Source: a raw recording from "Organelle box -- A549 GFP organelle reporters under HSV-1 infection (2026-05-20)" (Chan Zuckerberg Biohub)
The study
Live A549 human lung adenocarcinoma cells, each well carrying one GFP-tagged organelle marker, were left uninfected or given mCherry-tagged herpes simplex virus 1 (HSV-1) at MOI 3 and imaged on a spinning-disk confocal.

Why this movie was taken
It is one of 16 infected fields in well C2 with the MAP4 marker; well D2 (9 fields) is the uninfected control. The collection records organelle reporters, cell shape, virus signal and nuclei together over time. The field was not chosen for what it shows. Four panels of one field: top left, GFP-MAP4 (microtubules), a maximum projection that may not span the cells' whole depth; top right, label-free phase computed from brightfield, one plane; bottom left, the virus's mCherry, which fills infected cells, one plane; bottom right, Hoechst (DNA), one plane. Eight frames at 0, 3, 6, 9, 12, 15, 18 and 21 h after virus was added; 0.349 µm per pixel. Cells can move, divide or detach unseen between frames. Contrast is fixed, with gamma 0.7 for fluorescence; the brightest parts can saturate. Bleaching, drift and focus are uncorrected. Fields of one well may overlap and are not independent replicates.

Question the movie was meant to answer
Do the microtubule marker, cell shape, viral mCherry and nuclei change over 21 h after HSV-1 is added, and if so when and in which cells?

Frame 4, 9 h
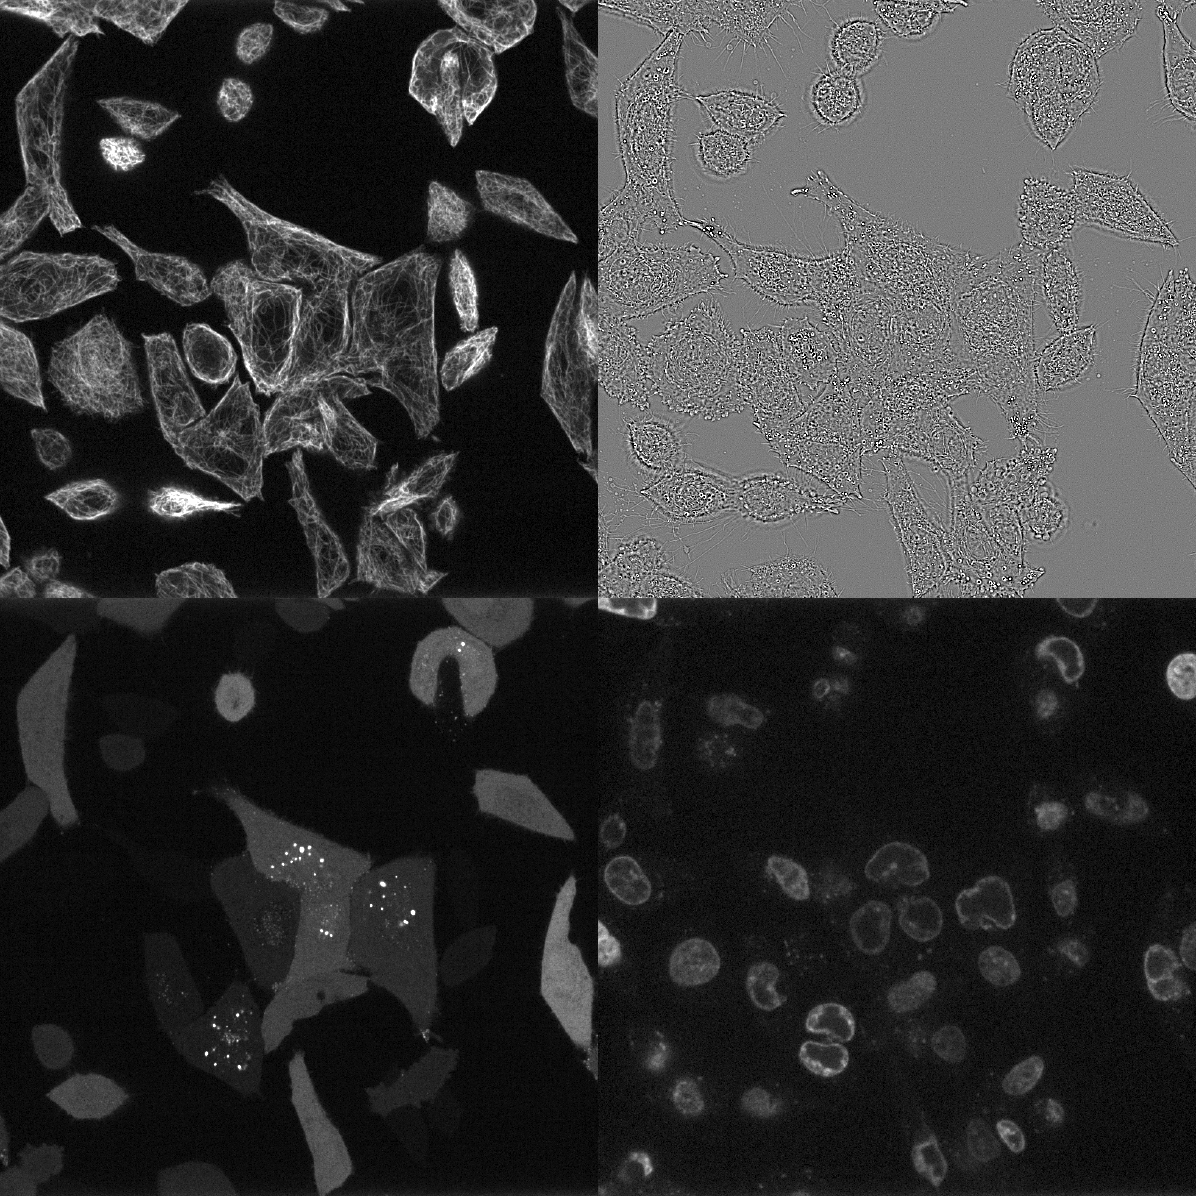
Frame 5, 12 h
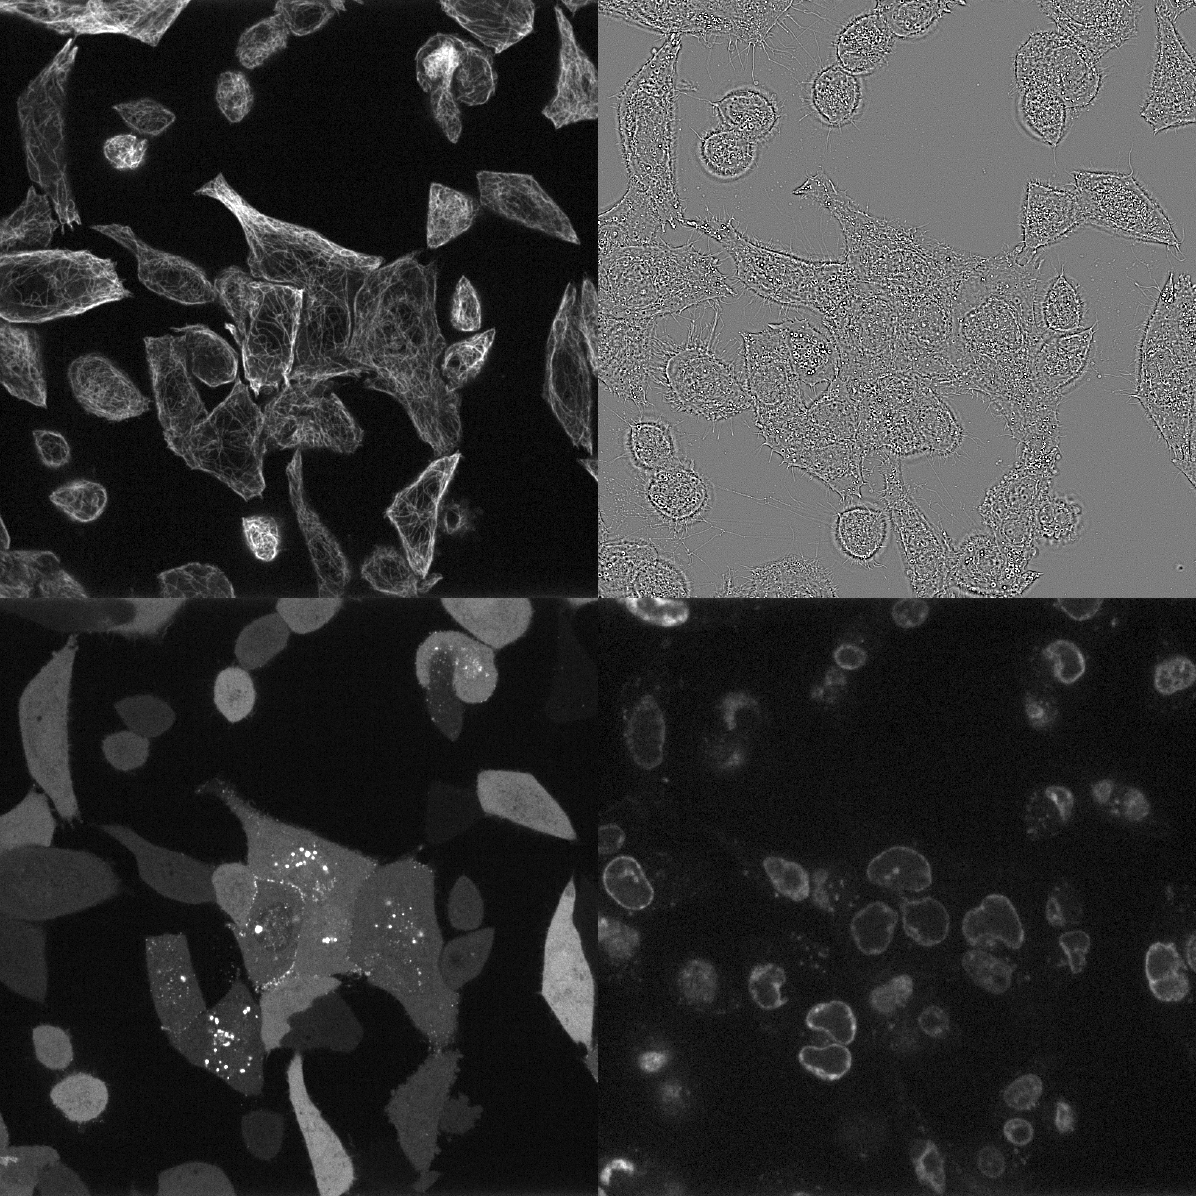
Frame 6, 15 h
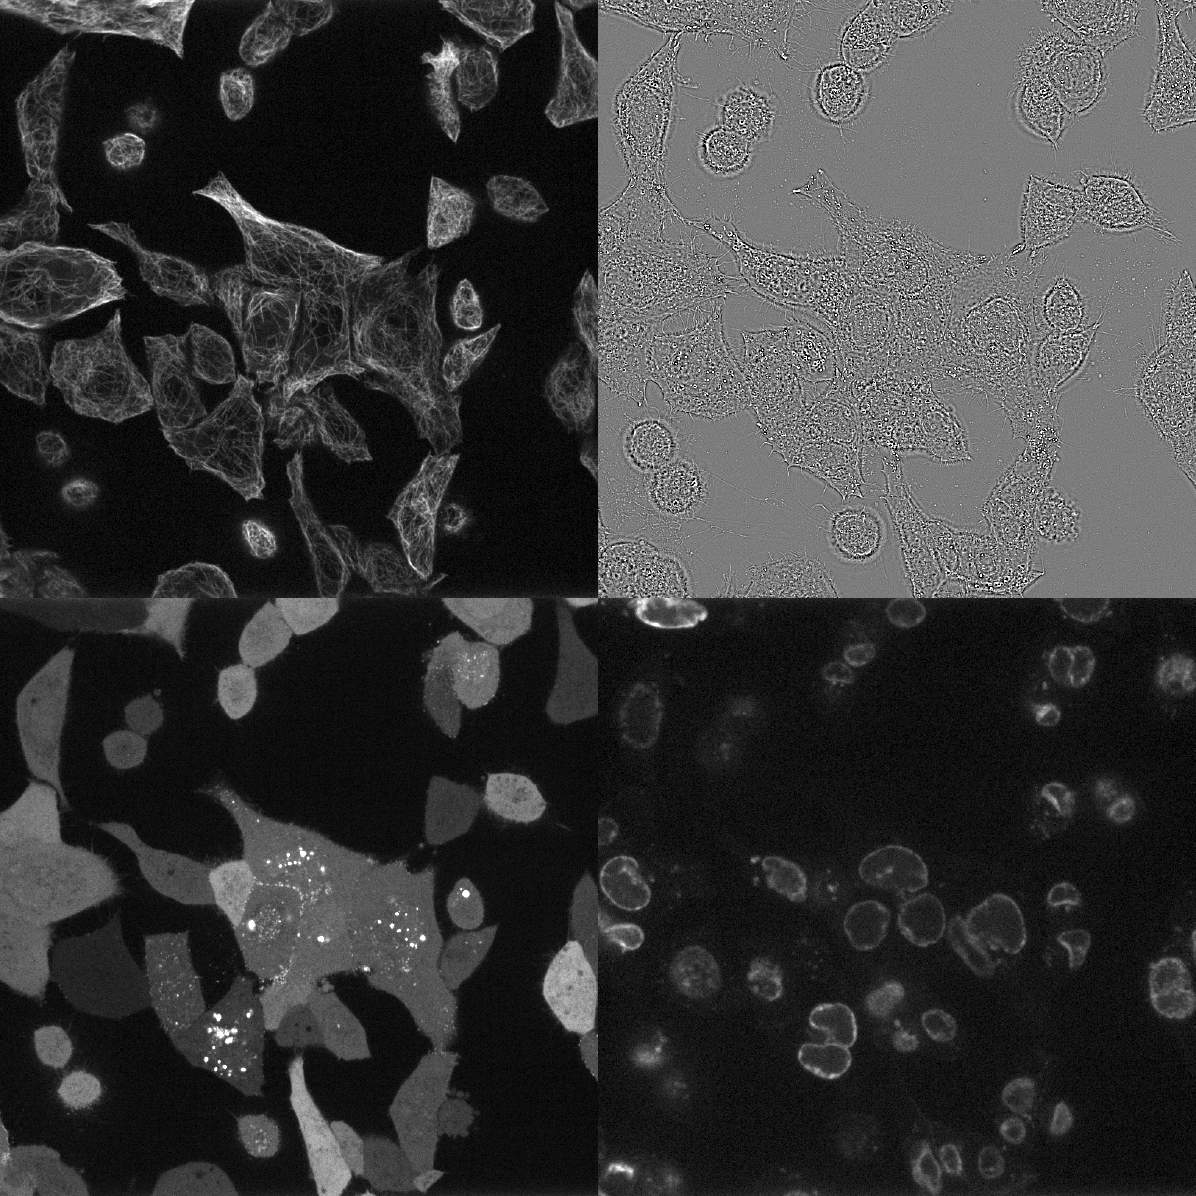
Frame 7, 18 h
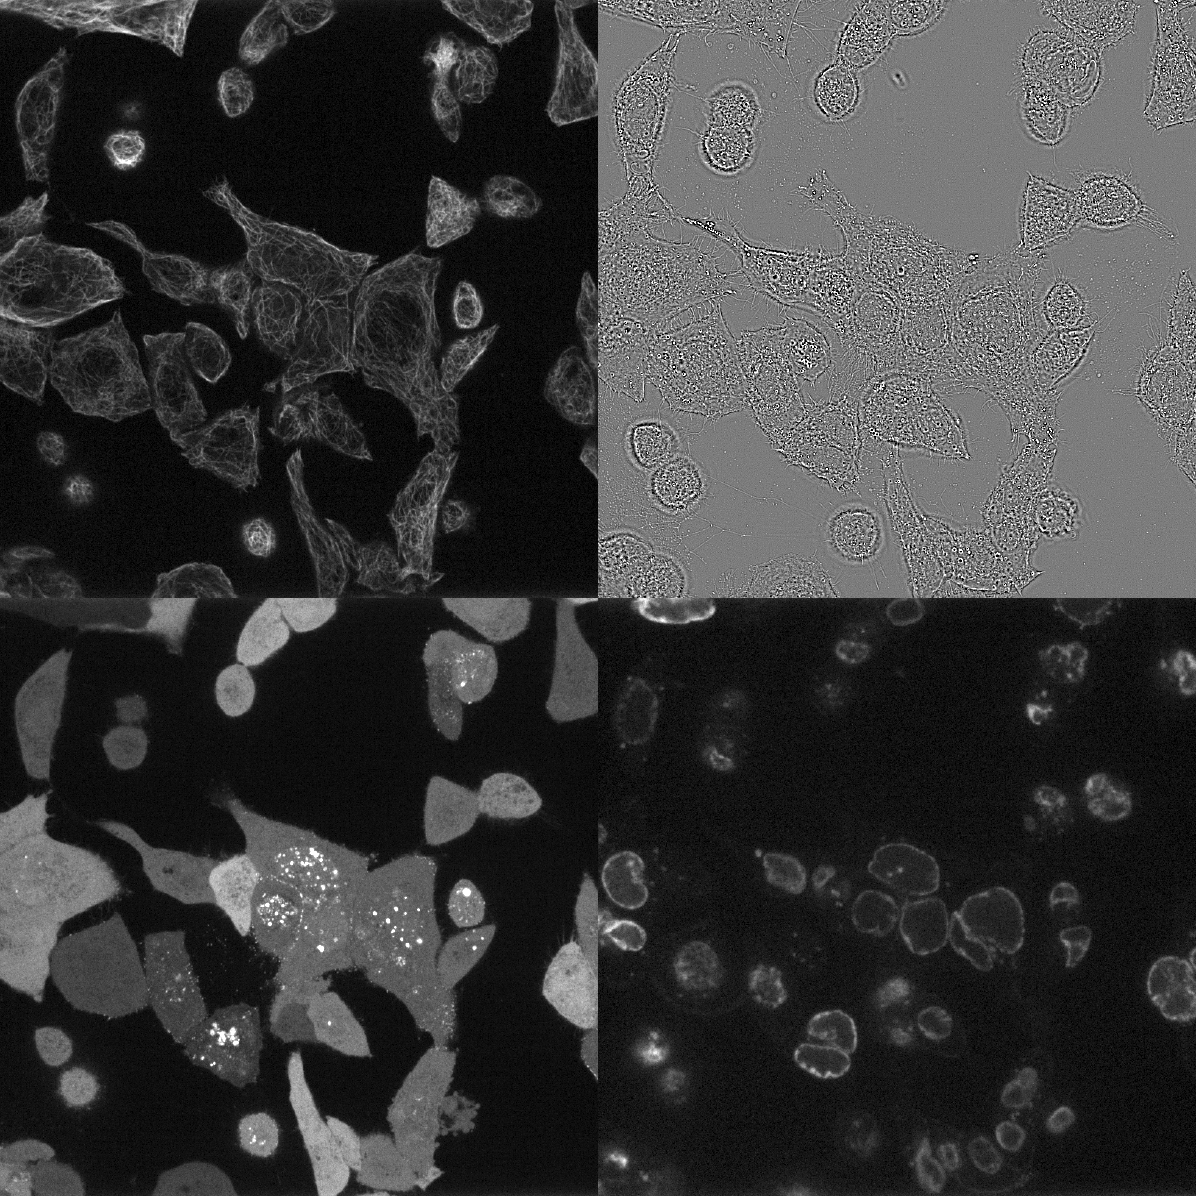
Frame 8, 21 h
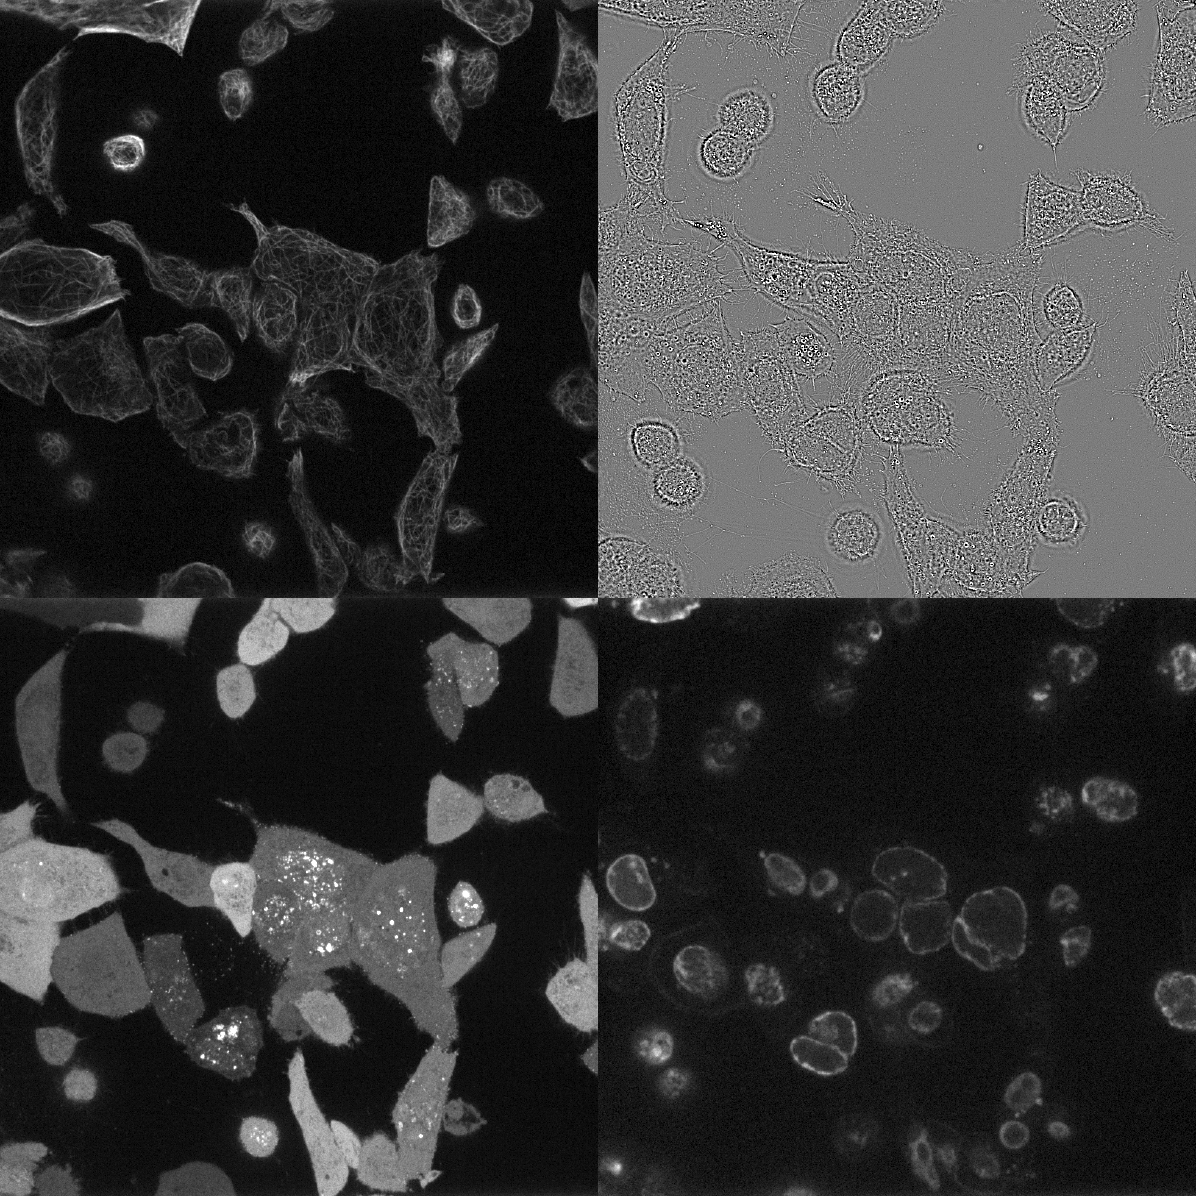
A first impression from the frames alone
Intranuclear mCherry puncta are concentrated in joined, spread cells, while many isolated, more brightly filled cells stay smooth. Seen: from 9 h the brightest puncta lie inside rimmed nuclei of island cells. Many isolated or contracted cells reach equal or higher diffuse mCherry by 15-21 h with few or no puncta, so puncta do not simply follow reporter amount. Known: some fluorescent capsid-protein fusions form nuclear aggregates, but the tag here is not stated. Inference: cell spreading, contact, nuclear volume or infection stage may decide whether virus protein condenses in the nucleus or stays diffuse. Focus is the main rival, since flat cells show their nuclei better in a single plane.

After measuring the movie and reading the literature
Nuclear virus specks: strong in island, no rule
In four herpes-infected fields of one well, 13 of 98 scored cell nuclei had bright specks of the virus's red label at 21 h; the specks were frequent in one joined island of cells (3 of 5 nuclei), but touching neighbours (11 of 71, against 2 of 27 not touching) or being spread out did not reliably predict them.

First, what is missing or came out against the claim. The virus's tag is not stated, mCherry has no z-stack, and all infected fields come from one well, so cause cannot be tested. The reader's association with joined, spread cells does not hold as a general rule.

The puncta are real. In the main field they lie mostly within Hoechst-rimmed nuclei of the island and the triangular cell from 9 h, and in one nucleus at 6 h. The same detector finds none in nuclei of two uninfected fields. The mCherry is a single slice, so projection cannot have made them. Display gamma was undone, but saturation, down-sizing and the single plane can hide dim or out-of-plane spots: injected dim spots are lost in bright cells.

At 21 h 13 of 98 scored nuclei are punctate: 3/5 in the island, 6/24 in the rest of the main field, 4/69 in the other three. The island does stand out, but it was picked for its puncta. Punctate and other nuclei have similar median diffuse signal, so amount does not simply decide; one smooth nucleus has three times the diffuse signal of the triangular cell.

Joined cells are enriched at 9 h (14/43 against 1/25, p 0.006), but not at 15 or 21 h. Without the main movie, p is 0.13 at 9 h; matched for edge sharpness, 0.09. Area shows nothing at 9 h and an association at 15 h that weakens without the island. Small isolated cells also have puncta, and of 25 joined, spread, sharper nuclei at 21 h, 16 have at most one spot.

Edge sharpness is the most consistent correlate. It reflects focus but also chromatin margination, so focus and stage cannot be separated. Punctate nuclei cluster in space, so cells are not independent. Where puncta appear, they do so early: 22 of 26 tracked nuclei in the first positive frame or the next. They do not always last: 5 of 10 still tracked are punctate at 21 h. Island mCherry evens out, which suggests but does not show fusion.

My inference is a structural, probably capsid, fusion that aggregates in a minority of cells. The nearest paper I opened, PMC3432071, reports nuclear aggregates of tagged VP26 in a fraction of cells, depending on tag, cell type and progression. What is left as new is small: a count in A549 cells with an unnamed reporter, and a mostly negative test of contact and spreading. An early contact effect or local sharing of the punctate state is possible (about 8%).

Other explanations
1. Focus / single plane (about 50% that it makes part of the pattern). For: Hoechst edge sharpness is the most consistent correlate within movies (p 0.0002, 0.0002, 0.008 at 9, 15, 21 h), and matching on it weakens the contact effect. Against as whole story: in the sharper half, most nuclei are still not punctate (a check tests; 6/25 joined-spread); without island at 21 h sharpness p 0.075. Sharpness also rises with chromatin margination, so it mixes focus with stage.
2. Contact promotes puncta early (about 12%). For: 9 h enrichment; it remains in a covariate model (coefficient 0.77, bootstrap 0.18 to 1.35) and stays at p<0.05 leaving out C2_10, C2_12 or C2_11 in turn. Against: p 0.13 leaving out main and 0.09 matched on sharpness; coefficient 0.04 at 15 and 21 h; post hoc cut-off; punctate nuclei cluster (0.50 v 0.22 expected, p 0.005), so cells are not independent; contact at 3 h equal (p 0.68, n 9 v 35).
3. Infection stage (about 25%). Ever punctate by first-positive frame: 8/20 (6 h), 8/36 (9 h), 5/20 (12 h), 0/5 (15 h); p 0.12.
4. Nuclear size (about 20%). Punctate nuclei larger at 15 h (228 v 160 um2, p 0.006) and 21 h (187 v 150, p 0.03); without island p 0.13, 0.34. May be a result of infection.
5. Mixed stock: fusion-expressing plus rearranged genomes (about 15%). Fits early, clustered phenotype; no genotype data; the 9-to-21 h loss of punctate status counts somewhat against it.
6. Masking in bright cells (contributes): a check. Cannot explain smooth dim cells such as smooth30.
7. Cell fusion in the island spreading material: cytosolic CV among tracked island nuclei 0.35 to 0.09 (6 nuclei at 9 h, 3 at 21 h) v 0.61-0.68 elsewhere. Suggestive, small; several island cells were punctate while levels still differed.

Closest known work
Nearest: PMC3432071 (opened in passages): tagged HSV-1 VP26 forms nuclear aggregates; cells classified none/single/grainy/aggregates; for one GFP fusion 25% of nuclei at 6 h and 70% at 10 h; depends on tag, site, cell type and progression. Same: nuclear bright bodies in a fraction of cells. Differs: tag known; mostly grainy rather than smooth cells; no A549 or shape/contact test in the passages read. Left as new: only the count in A549 with this unnamed reporter, and the (mostly negative) test against contact, area and reporter amount.
PMC5977239 (opened in passages): VP26-mNeonGreen HSV-2; monomeric tags in earlier viruses reduced but did not eliminate aggregates; some constructs reverted to non-fluorescent virus; some rounded cells without distinct fluorescence structure. Differs: HSV-2, no shape test.
PMC12262588 (opened in passages): HSV-1 raises nuclear fluidity and enables condensates; nuclear volume rises. Differs: other condensates; no contact test in passages read.
PMC2913958 (abstract only): VP26 mutation, nuclear capsid aggregation. PMC8673650 (abstract only): capsid motion and marginated chromatin.

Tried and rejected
A looser spot detector flagged over 1,000 points per frame, mostly edges and noise; replaced. A first foreground mask was too wide; tightened. Nuclei with nuclear/ring ratio >=2 (poor segmentation, mainly round cells) were excluded; putting them back leaves 14/43 v 1/25, 13/79 v 2/30, 12/76 v 3/34. High correlations at other field offsets come from thin strips or change between frames; not treated as overlaps. Contact thresholds 0.2-0.6 were scanned: at 21 h a 0.6 threshold reverses the direction (1/29 v 12/69). Many tests were run without correction for multiplicity. Areas are watershed estimates; binucleate cells may be split or merged; frame-to-frame tracks are nearest-position links.

